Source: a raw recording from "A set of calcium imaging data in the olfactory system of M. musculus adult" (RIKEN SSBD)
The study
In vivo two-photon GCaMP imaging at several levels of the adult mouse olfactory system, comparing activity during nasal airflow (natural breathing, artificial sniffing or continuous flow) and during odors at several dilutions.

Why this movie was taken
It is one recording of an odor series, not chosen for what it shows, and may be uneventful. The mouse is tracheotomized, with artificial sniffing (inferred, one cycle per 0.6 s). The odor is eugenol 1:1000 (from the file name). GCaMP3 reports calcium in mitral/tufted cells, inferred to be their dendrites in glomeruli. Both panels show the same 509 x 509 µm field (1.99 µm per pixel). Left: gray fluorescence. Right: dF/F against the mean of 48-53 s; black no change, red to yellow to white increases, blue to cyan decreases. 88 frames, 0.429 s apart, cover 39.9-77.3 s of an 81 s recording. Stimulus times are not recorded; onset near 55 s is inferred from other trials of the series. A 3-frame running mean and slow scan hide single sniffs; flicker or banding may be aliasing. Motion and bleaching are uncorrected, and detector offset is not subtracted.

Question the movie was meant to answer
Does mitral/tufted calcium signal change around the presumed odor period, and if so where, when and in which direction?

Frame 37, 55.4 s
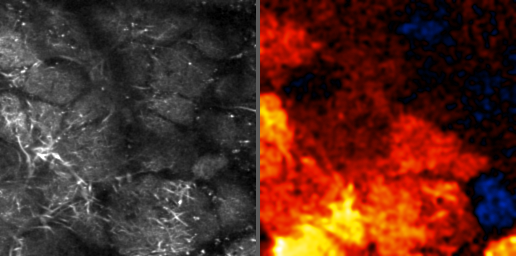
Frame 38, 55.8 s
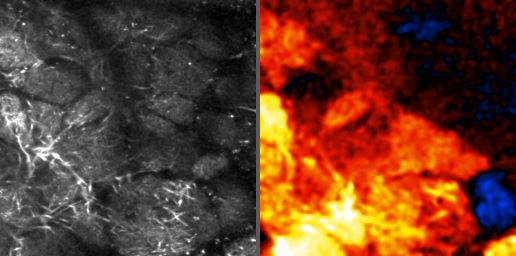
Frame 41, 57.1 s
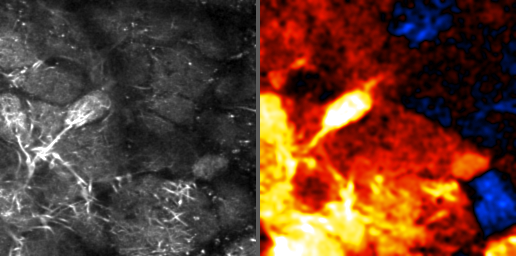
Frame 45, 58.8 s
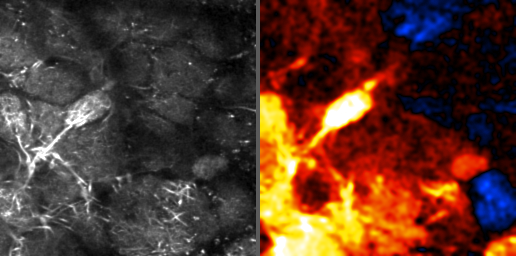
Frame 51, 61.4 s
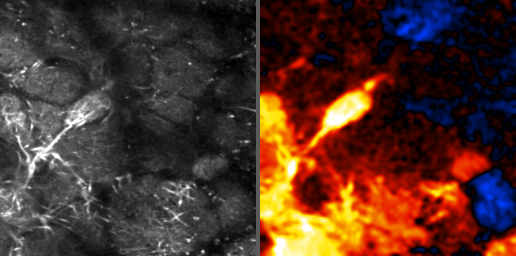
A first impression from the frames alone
A late-recruited glomerulus turns upward again at odor offset. Seen: the tuft is indistinguishable from its surroundings at 55.4 s and among the strongest by 57.1 s. After a long decline it reverses from about 68-70% to 87% at 67.8 s while the left-edge tuft falls to reference, then decays to near reference by about 74.3 s. Known: calcium clearance and indicator decay cannot produce a rise. Inference: delayed onset and offset surge together suggest an excited tuft that is partly restrained during odor, or a receptor driven best at intermediate concentration, which the odor passes through as it rises and as it leaves.

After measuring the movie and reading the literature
Late-starting glomerulus brightens again when odor ends
In one imaged field of a mouse smelling eugenol, one glomerulus-like dendritic tuft starts about 0.8 s later than another tuft in all three trials and rises again as that tuft switches off, plainly in two trials and only after background subtraction in the third; the cause is untested.

What cannot be said comes first. These are three trials of one field, one odor and one dilution, without a valve control, odor trace or blocked inhibition. They establish a time course in one tuft, not its cause.

Eugenol excites much of this field of mitral/tufted dendrites. Most excited places start near 55 s, sag through the odor and fall near 67 s. One elongated tuft, probably one glomerulus, starts about 0.8 s after a tuft in the same image rows, in 3 of 3 trials. When that other tuft collapses and then undershoots, the late one brightens again: 71 to 91%, 76 to 82% and 70 to 83% dF/F in the decoded colour panel. With the local surround removed, the offset rise is 56, 24 and 44 units, where the long decay never exceeds 4.

The weak case is trial 8: its plain three-frame average does not rise, only half its pixels do, and nearness to the rising upper-left glomerulus predicts the pattern better than the tuft's own response. Stray light may help there. It is not the whole story, because a branch-point patch well away from that glomerulus shares the late start and the second rise in 3 of 3 trials. The shaft between rises in raw signal only in trial 7. Motion, repeated frames, scan order and sniff aliasing do not explain the event, and a running mean can blur a rise but cannot make one from a falling signal.

The cause stays open. Release from inhibition fits the timing: the left tuft's steepest fall and this tuft's steepest rise share a frame in 3 of 3 trials, and two of three suppressed regions recover then. I give it about 0.4. Against it, there is no early dip, one suppressed region does not recover, and a lower-left spot rises at offset in 3 of 3 trials although it starts early, so delay and offset rise need not be one mechanism. An intermediate-concentration optimum predicts an early rather than late start. A switch-off airflow transient cannot be excluded.

In kind this is familiar. The nearest paper I opened, PMC13066794, shows inverted post-odor patterns and rebound in the same dendrites; PMC4219419 shows delayed and off responses of mitral cells; PMC11908152 shows that non-monotonic concentration curves are common. I did not find late excitation paired with a second rise in one tuft in the passages read. The source paper could not be found, so whether it plots this is unknown.

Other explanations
1. Receptor or circuit optimum at intermediate concentration, about 0.2. For: long tail and a rise as odor presumably clears. Against: a high-affinity input should start early or peak twice at onset; the tuft starts late with one onset peak, though brief early events could be hidden by the 3-frame mean. Overlaps with the best explanation if the optimum is made by inhibition.
2. Airflow or valve transient at switch-off, about 0.2. For: several sites, including the mildly excited upper-left glomerulus, rise in the same frame or one earlier, and no control exists. Against: 92-98% of excited pixels do not rise.
3. Slow odor arrival and clearance at these receptors, about 0.1 alone. Explains late on and late off; a positive slow filter alone gives no rise.
4. Rebound or plateau firing of the cells themselves, about 0.05; not separable.
5. Motion, aliasing, scan order or light from the upper-left glomerulus, about 0.05 as the whole explanation. Against: shift at most 0.1 px, tiny ripple, same rows, falling surround, and the remote branch point rising 3 of 3. For: in trial 8 nearness to that glomerulus predicts the rise better than own response, so bleed may contribute there.

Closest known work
Nearest: PMC13066794 (opened, passages read). Same: two-photon calcium signals from mitral/tufted dendrites in mouse glomeruli, an OFF population pattern inverted relative to ON, and rebound excitation after suppression. Differs: it stresses nearly mutually exclusive ON and OFF ensembles; here one tuft is excited and then rises again. What is left as new is only this pairing of late excitation with a second rise, in one tuft.
PMC11908152 (opened, passages; preprint): nearly half of mitral/tufted glomeruli rise then fall with concentration; in its model this needs interglomerular inhibition and arises mostly from high-affinity input. Differs: the model omits time.
PMC4219419 (opened, passages): mitral cells show slow, delayed and occasional off-responses; none detected in almost 1,000 external tufted cell-odor pairs. Differs: pairing not described in passages read.
PMC6397952 (opened, passages): some mitral/tufted cells respond to concentration decrements. Differs: concentration steps, spike counts.
PMC8059884 (opened, passages): glutamate input to glomeruli includes slow rises and slow return after offset. Differs: input signal, no offset rise in passages read.
PMC3578271 (opened, passages): OFF responses in juxtaglomerular neurons. Differs: cell type.

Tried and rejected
Rejected: motion, repeated frames, saturation; sniff aliasing as source, ripple too small; scan order, same rows; surround light, since the surround falls. Not fully rejected: light from the upper-left glomerulus in trial 8.
Corrected from my first draft: the raw shaft does not rise in trial 9 (nor 8), so I now rely on the branch-point patch and on surround-subtracted shaft values; the '97% of suppressed pixels' used a maximum of three frames and stands for only 3 regions, 2 of which rise, so it is restated with means, shams and region counts.
Looked for and not found: an inhibitory dip at onset. Rough calcium deconvolution (tau 0.5 and 1.8 s) still leaves a rise in estimated drive at offset.
Movie processing: the 3-frame mean, blur, colour display and 39.9-77.3 s excerpt can blur timing and lower or round peaks, and the uncorrected detector offset scales dF/F; with positive weights a running mean cannot create a rise of several frames from a falling signal. The reference window does not change the sign of a rise.

